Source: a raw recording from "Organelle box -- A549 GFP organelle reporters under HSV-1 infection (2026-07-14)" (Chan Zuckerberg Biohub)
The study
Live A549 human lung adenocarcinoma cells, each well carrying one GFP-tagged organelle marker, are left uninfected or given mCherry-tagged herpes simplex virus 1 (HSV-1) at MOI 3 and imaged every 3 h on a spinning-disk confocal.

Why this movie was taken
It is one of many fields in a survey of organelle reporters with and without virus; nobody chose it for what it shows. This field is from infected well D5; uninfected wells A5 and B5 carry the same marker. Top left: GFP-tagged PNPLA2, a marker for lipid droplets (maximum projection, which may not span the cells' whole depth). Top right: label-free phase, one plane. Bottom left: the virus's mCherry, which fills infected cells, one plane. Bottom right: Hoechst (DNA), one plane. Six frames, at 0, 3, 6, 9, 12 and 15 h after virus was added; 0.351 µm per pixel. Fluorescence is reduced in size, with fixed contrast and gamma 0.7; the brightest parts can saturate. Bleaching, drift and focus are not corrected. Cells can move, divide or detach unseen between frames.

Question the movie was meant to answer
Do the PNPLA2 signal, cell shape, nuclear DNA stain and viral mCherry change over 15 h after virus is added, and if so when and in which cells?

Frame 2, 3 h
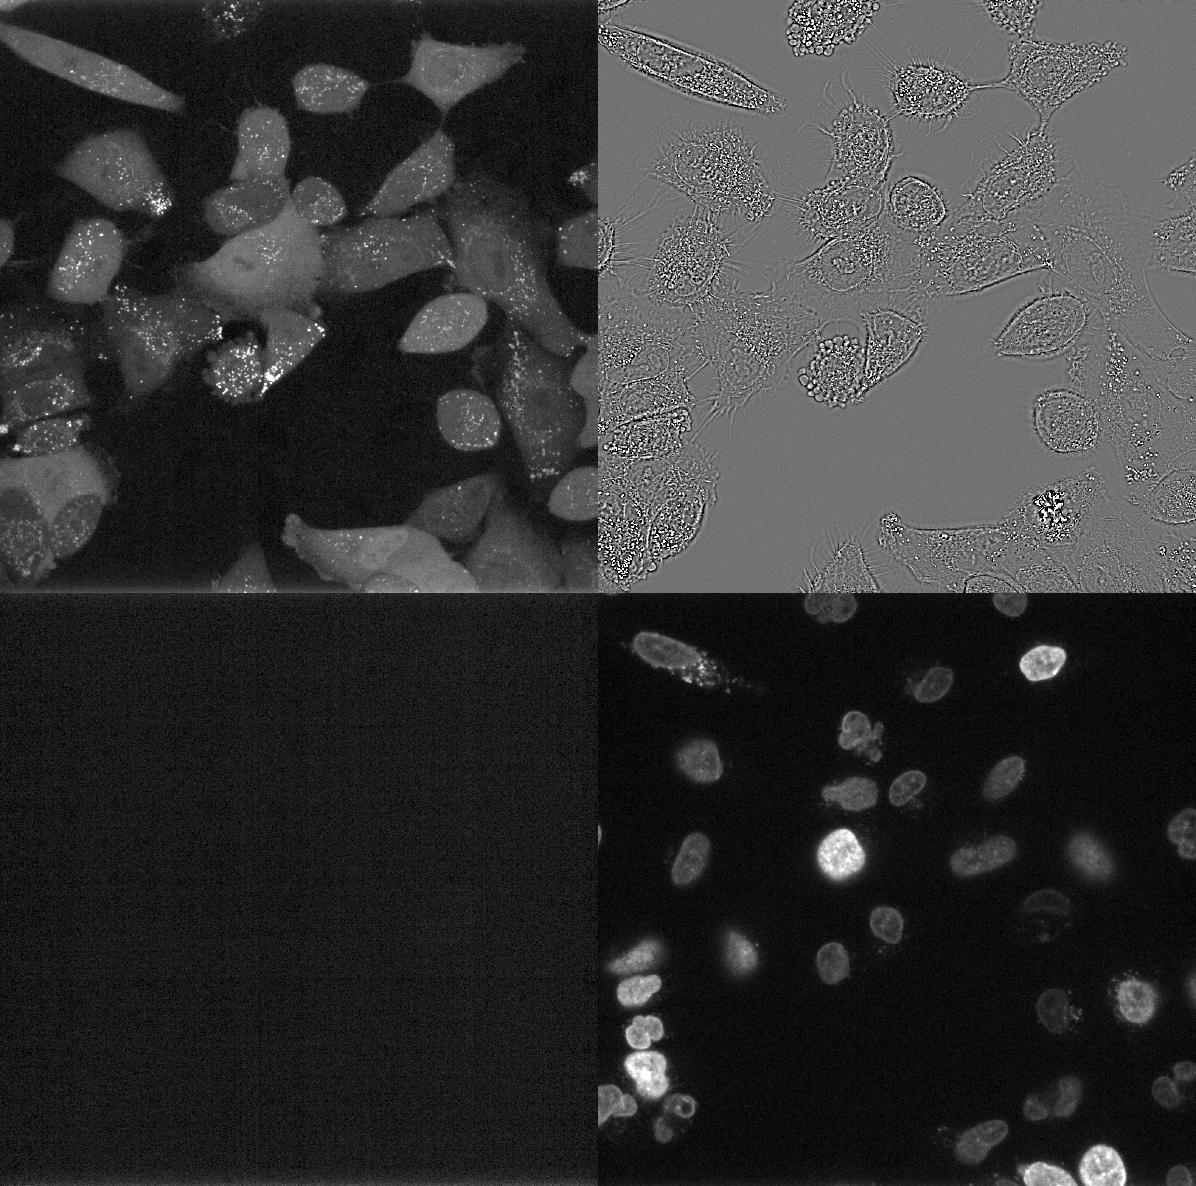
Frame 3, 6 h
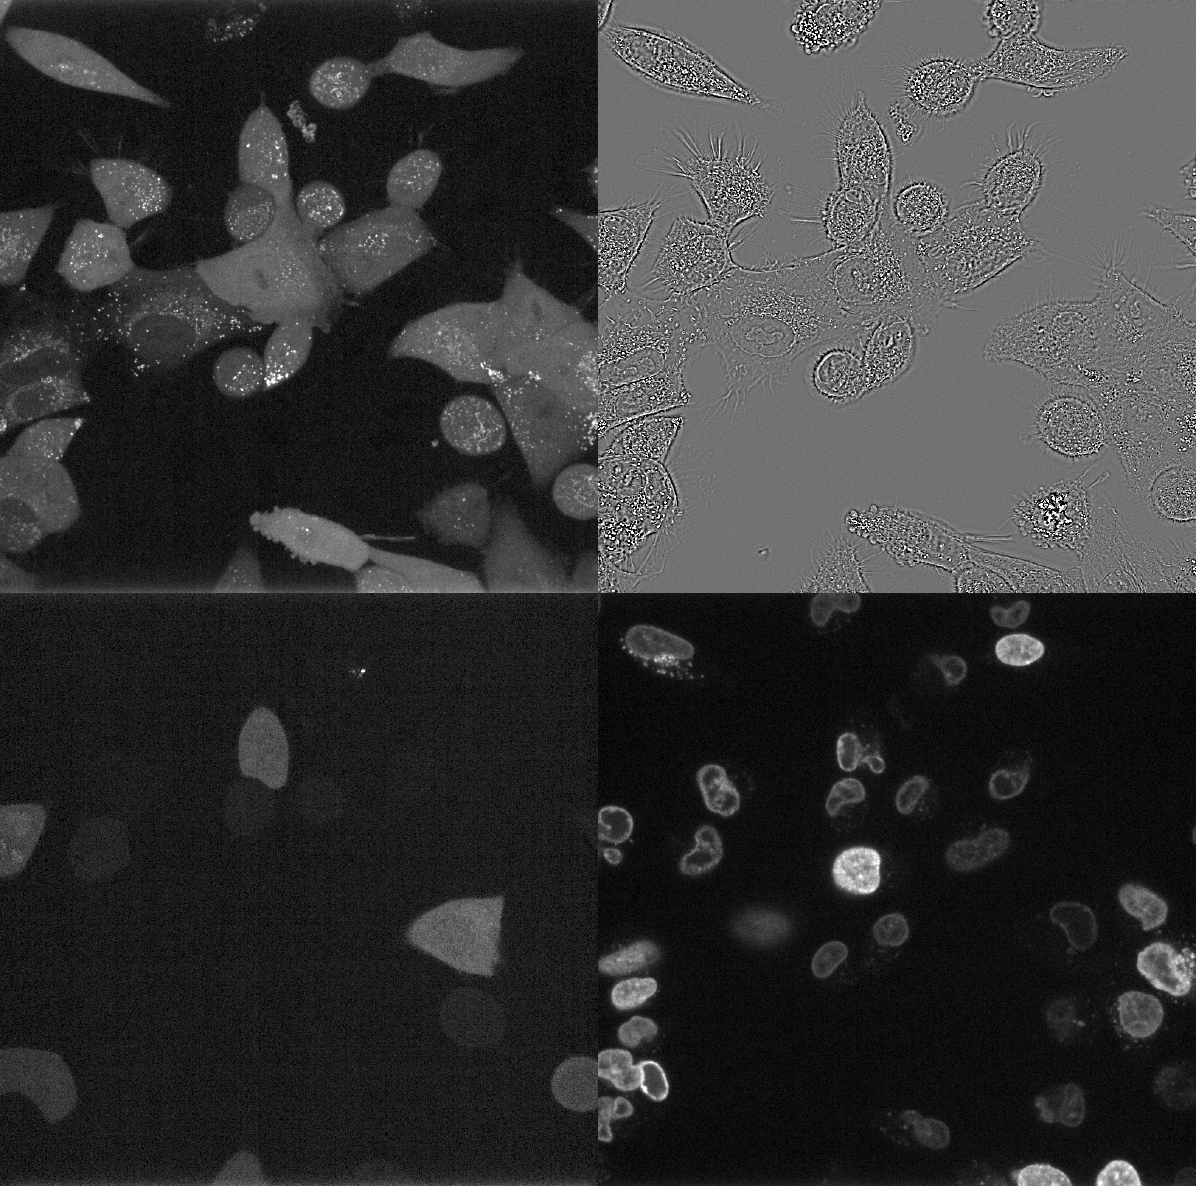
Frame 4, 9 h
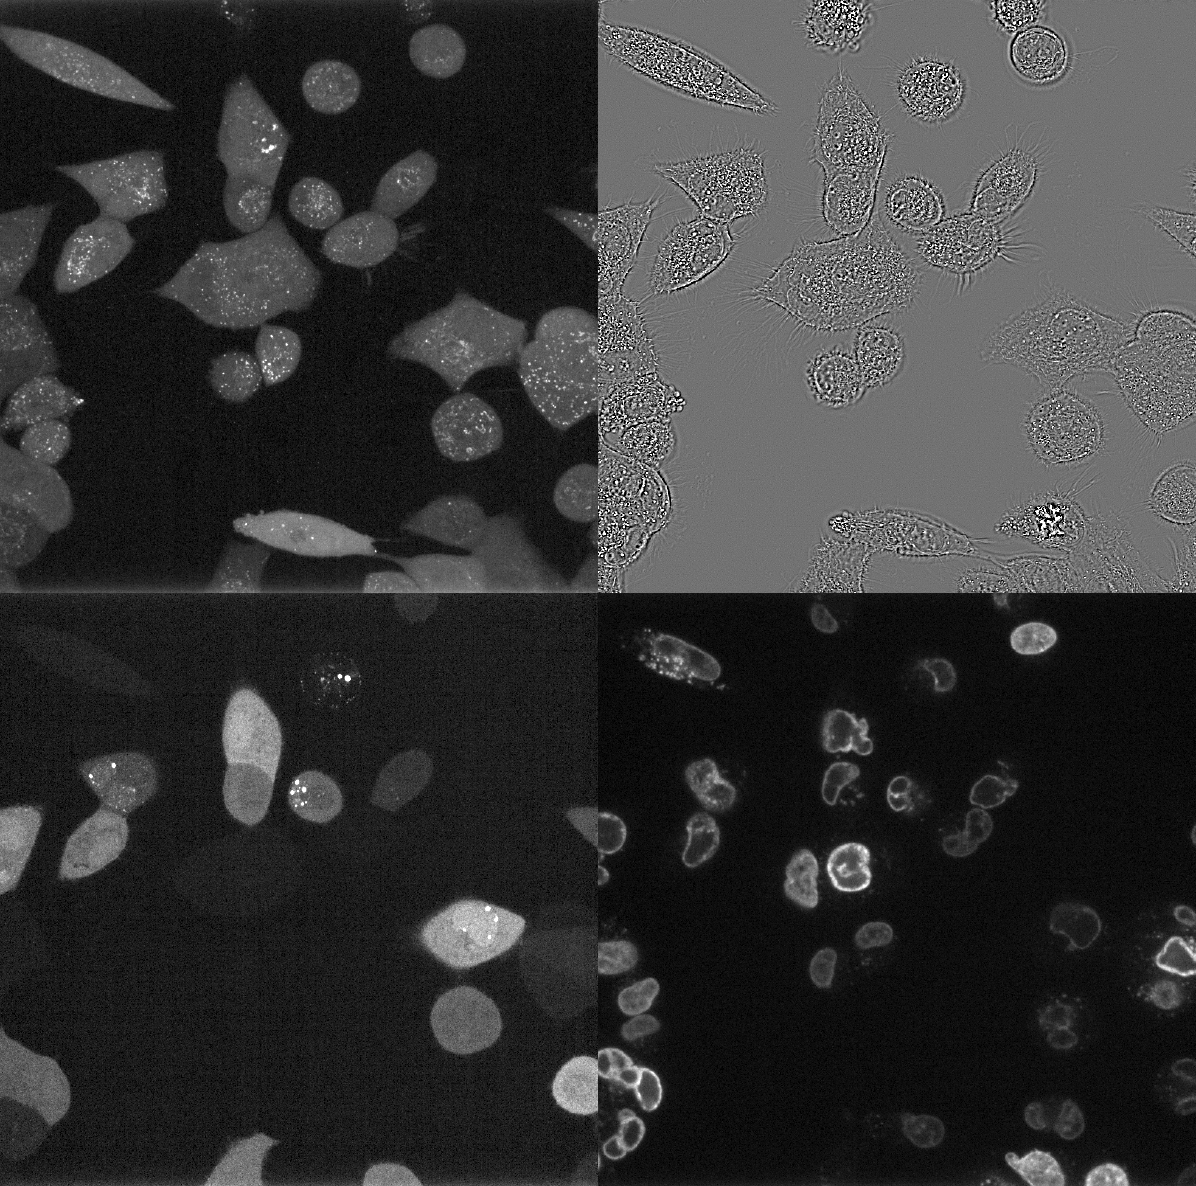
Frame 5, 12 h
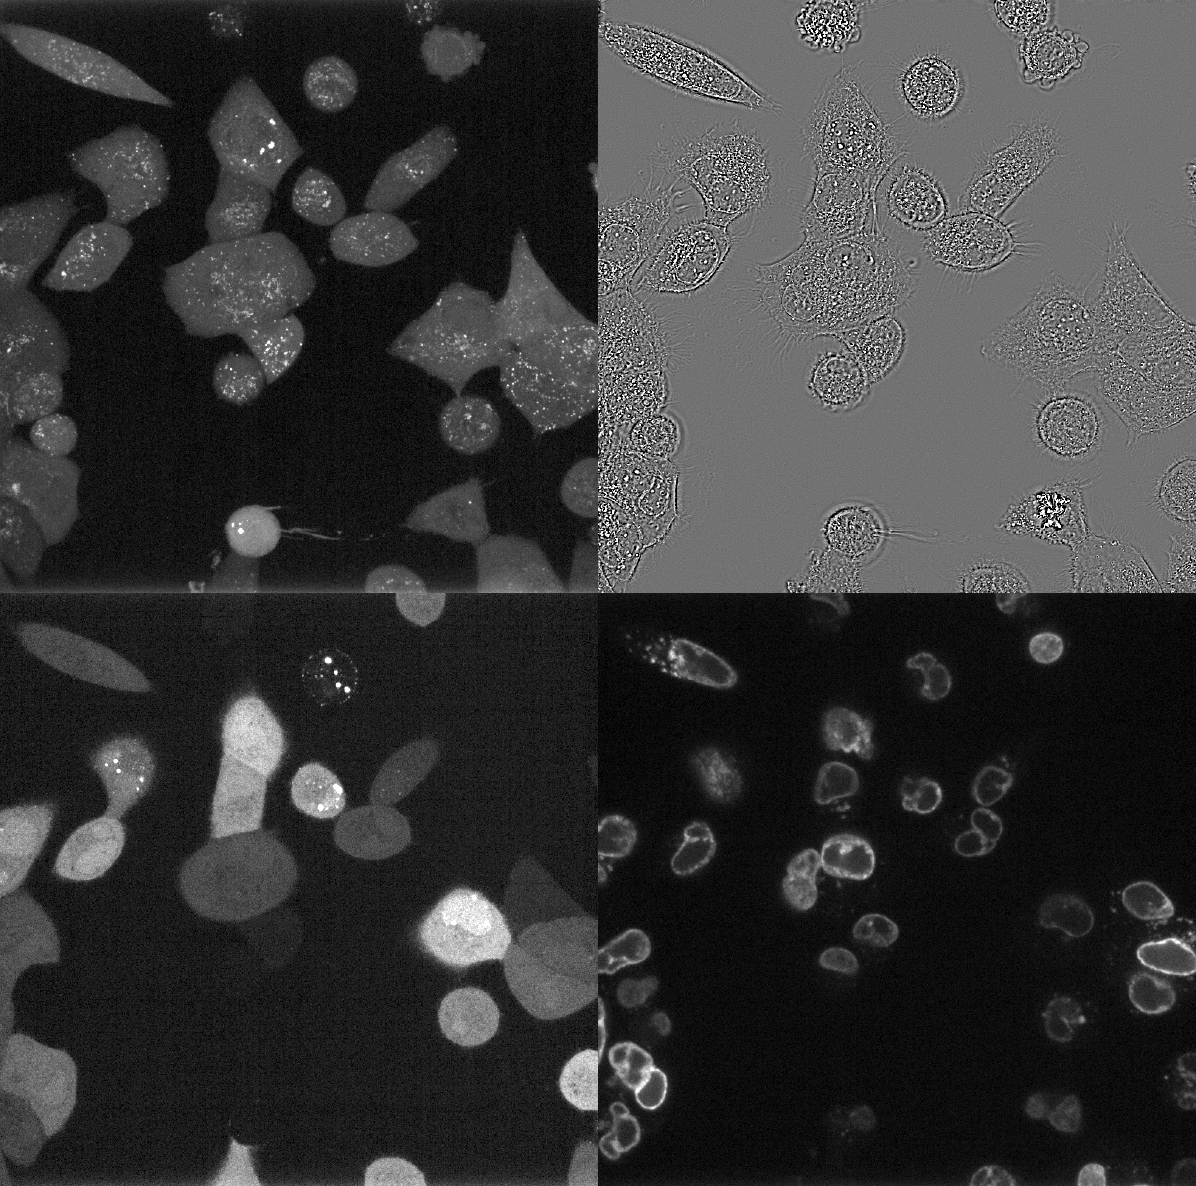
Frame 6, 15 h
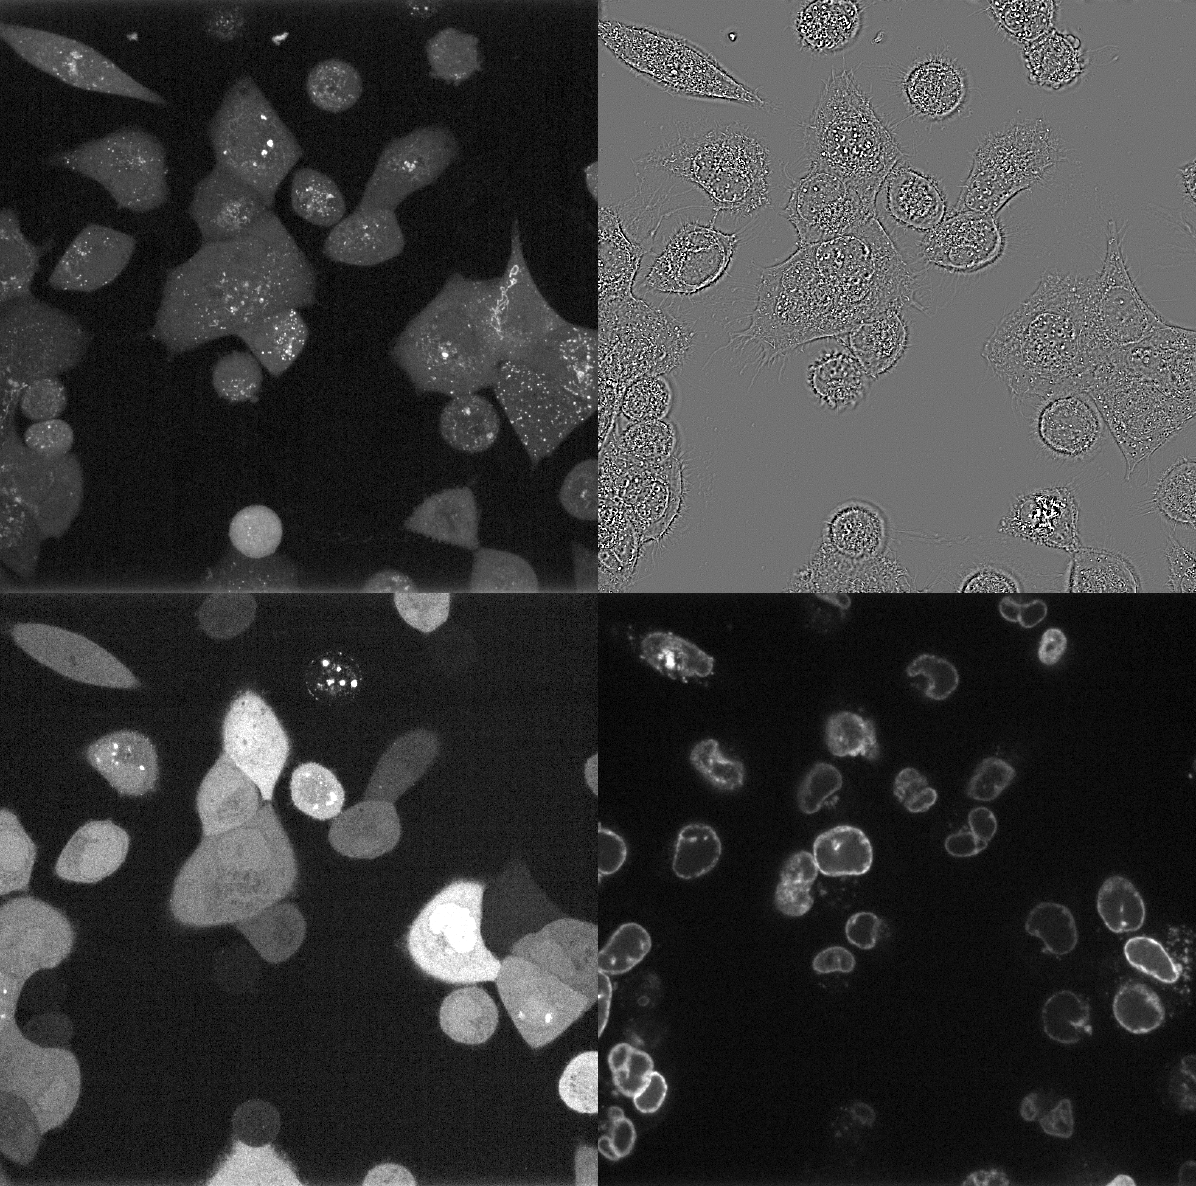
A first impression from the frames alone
PNPLA2 lies in a beaded, branching network instead of scattered droplets. Seen: at 15 h PNPLA2 runs in connected beaded lines toward the apex of this cell, while its neighbour keeps separate puncta; finer strands appear at 6 h in another cell. Known: PNPLA2 normally sits on droplet surfaces and in the cytosol, and droplets can travel on microtubules. Inference: droplets may be aligned on bundled microtubules, or the lipase may have moved onto ER or mitochondria. Both cells have weak viral signal, so this could be a brief early-infection state that a 3 h interval mostly misses. The background does not explain it.

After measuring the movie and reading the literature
Fat-droplet enzyme seen on threads during herpes infection
In 11 cells (or cell groups) from four herpes-infected fields, and in none found in two uninfected fields, a GFP-tagged enzyme that normally dots fat droplets appeared as long branching threads, often around the time the viral red signal appeared; what the threads are, and whether the virus causes them, is untested.

First, what could not be tested. There is no z-stack, organelle co-marker, stress control or minute-scale imaging, and no second scorer. The automatic totals of line-like signal did not separate infected from uninfected fields, because crowded droplets also score as lines. The comparison therefore rests on visual scoring by one reader who had already seen the fields.

PNPLA2 (ATGL) starts triglyceride breakdown. Its GFP fusion normally appears as cytosolic haze plus droplets, with a faint perinuclear reticulum in some uninfected cells. The first reader's observation is real: at 15 h one weakly mCherry-positive cell carries a branching, looped strand traced for about 26 µm, above background throughout and hardly saturated. Three hours before it had only puncta. The rounded cell at 6 h carries a thinner strand that becomes curls, then puncta.

It is not one odd cell. Of 72 shuffled candidate crops, 12 of 48 infected and 0 of 24 uninfected were definite networks, from 11 cells or groups. Repeats are clear in D5_11 and C5_2, so in both infected wells, and weak in C5_6. Droplet crowding may have hidden fainter threads in the uninfected crops.

Timing is suggestive. The network falls in the first mCherry-positive frame in 7 of 11 cells, the second in 3, and one cell is negative. About 36% of positive nucleus-frames are first-positive, so this is an excess, but it is small, post hoc and shifts with the cut-off. Of 6 cells with a later frame, most lose or reduce the threads, two keep remnants and one is doubtfully tracked; five have no later frame. A C5_2 cell shows line-like signal over two frames. 'Temporary' is supported in several cells; 'under 3 h' is not.

What the threads are is unknown. Maximum projection could join signals at different depths, and beads closer than about 0.9 µm would merge, so tubules are inferred. Against a pure projection effect, droplet-rich uninfected cells gave none, though infected cells are rounder. Mitochondria are one candidate, since HSV-1 makes them branch (PMC9262197; PMC11045090), ER another (PMC3138737), endosomal tubules a third (PMC8262985). Droplets packed along microtubules and protein filaments remain possible. That virus, and not stress, causes it is untested.

The nearest paper opened, PMC9262197, already reports branched mitochondria in HSV-1 infection. Left as new is the PNPLA2 signal on a network and its loss in several cells. No paper accompanies the record, and searches of openly licensed papers found no such report. The z-stack and co-markers around mCherry onset, scored blind, would decide.

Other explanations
1. Droplets packed along microtubules (first reader's first idea), about 15%. For: radial or circumnuclear course in some cells; close beads would merge at about 0.9 µm. Against: low along-path variation, closed loops, sparse droplets 3 h before.
2. Maximum projection joining signals from different depths, membrane folds, or droplets moving during the z-stack, about 8%. It could create apparent branches and loops. Against: droplet-rich uninfected cells in the same projection gave 0 of 24. Infected cells round up and are thicker, so the control is imperfect. Only the z-stack can settle it.
3. Protein filaments/aggregates or another cytoskeletal structure, about 10%. For: straight fibres and a ring in D5_11 at 9 h (crop 59).
4. Display, saturation, repeated frame, debris, about 2%: little saturation, frames differ (correlation 0.60-0.80). Debris or retraction fibres made up 12 of the 72 crops but the scored networks are inside cells.
5. General rounding or stress as the cause instead of viral gene expression: not excluded, and overlaps with the best explanation. One network cell was mCherry-negative.

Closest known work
Nearest: PMC9262197 (opened, passages): HSV-1 cells by cryo soft X-ray tomography and MitoTracker; mitochondria become elongated and branched, sometimes one network, and droplets transiently enlarge early. Same: virus, branching thin network, early lipid-droplet change. Left as new: the triglyceride lipase PNPLA2 itself appearing on a network, and its loss in several cells by the next frame. If the threads are mitochondria, the network shape is already known and only the PNPLA2 signal on it is new.
PMC11045090 (opened, passages): mitochondria thin, elongated, perinuclear by 8-12 h. Differs: mouse cells, no PNPLA2.
PMC3138737 (opened, passages): ATGL accumulates on ER when delivery to droplets via GBF1/Arf1/COPI fails. Differs: no virus.
PMC8262985 (opened, passages): CHMP4C depletion in HSV-1-infected cells gives long transferrin-receptor tubules. Differs: needs depletion; endosomal marker.
PMC3669214 (opened, passages): PNPLA-GFP droplet-targeting motifs; the passages returned said nothing of tubules.
Abstract only: PMC8280141 (early transient droplet rise after viral infection), PMC8609356 (HSV-1 fragments mitochondria, the opposite direction), PMC7316345 (ATGL in HCV assembly).

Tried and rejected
Measurements against the reading:
- Ridge-skeleton counts and line-filter totals (a check: infected 184-648, uninfected 286-594 line pixels per 100,000) do not separate infected from uninfected; dense droplets score as lines. The detector therefore failed as an automatic test and only supplied candidates. The difference rests on one partly unblinded visual score.
- Top-three sampling could hide threads in droplet-rich uninfected fields.
- One trace (D5_11, 15 h) was above background for only 59% of its length.
- C5_6 gave one network, in an mCherry-negative cell with a perinuclear pattern not far from the uninfected reticulum.
- The timing count changes with the mCherry cut-off (cells a, k), and the main cell shows almost no mCherry change between 12 and 15 h (31→36).
- Residual threads in cells d and j, and line-like signal over two frames in a C5_2 cell, count against a state shorter than 3 h; cell i is doubtfully tracked.
- The nuclear mCherry rule gave 1-3 false positives per frame in uninfected B5_8.
One run gave no output. Four listed uninfected movies were not opened.

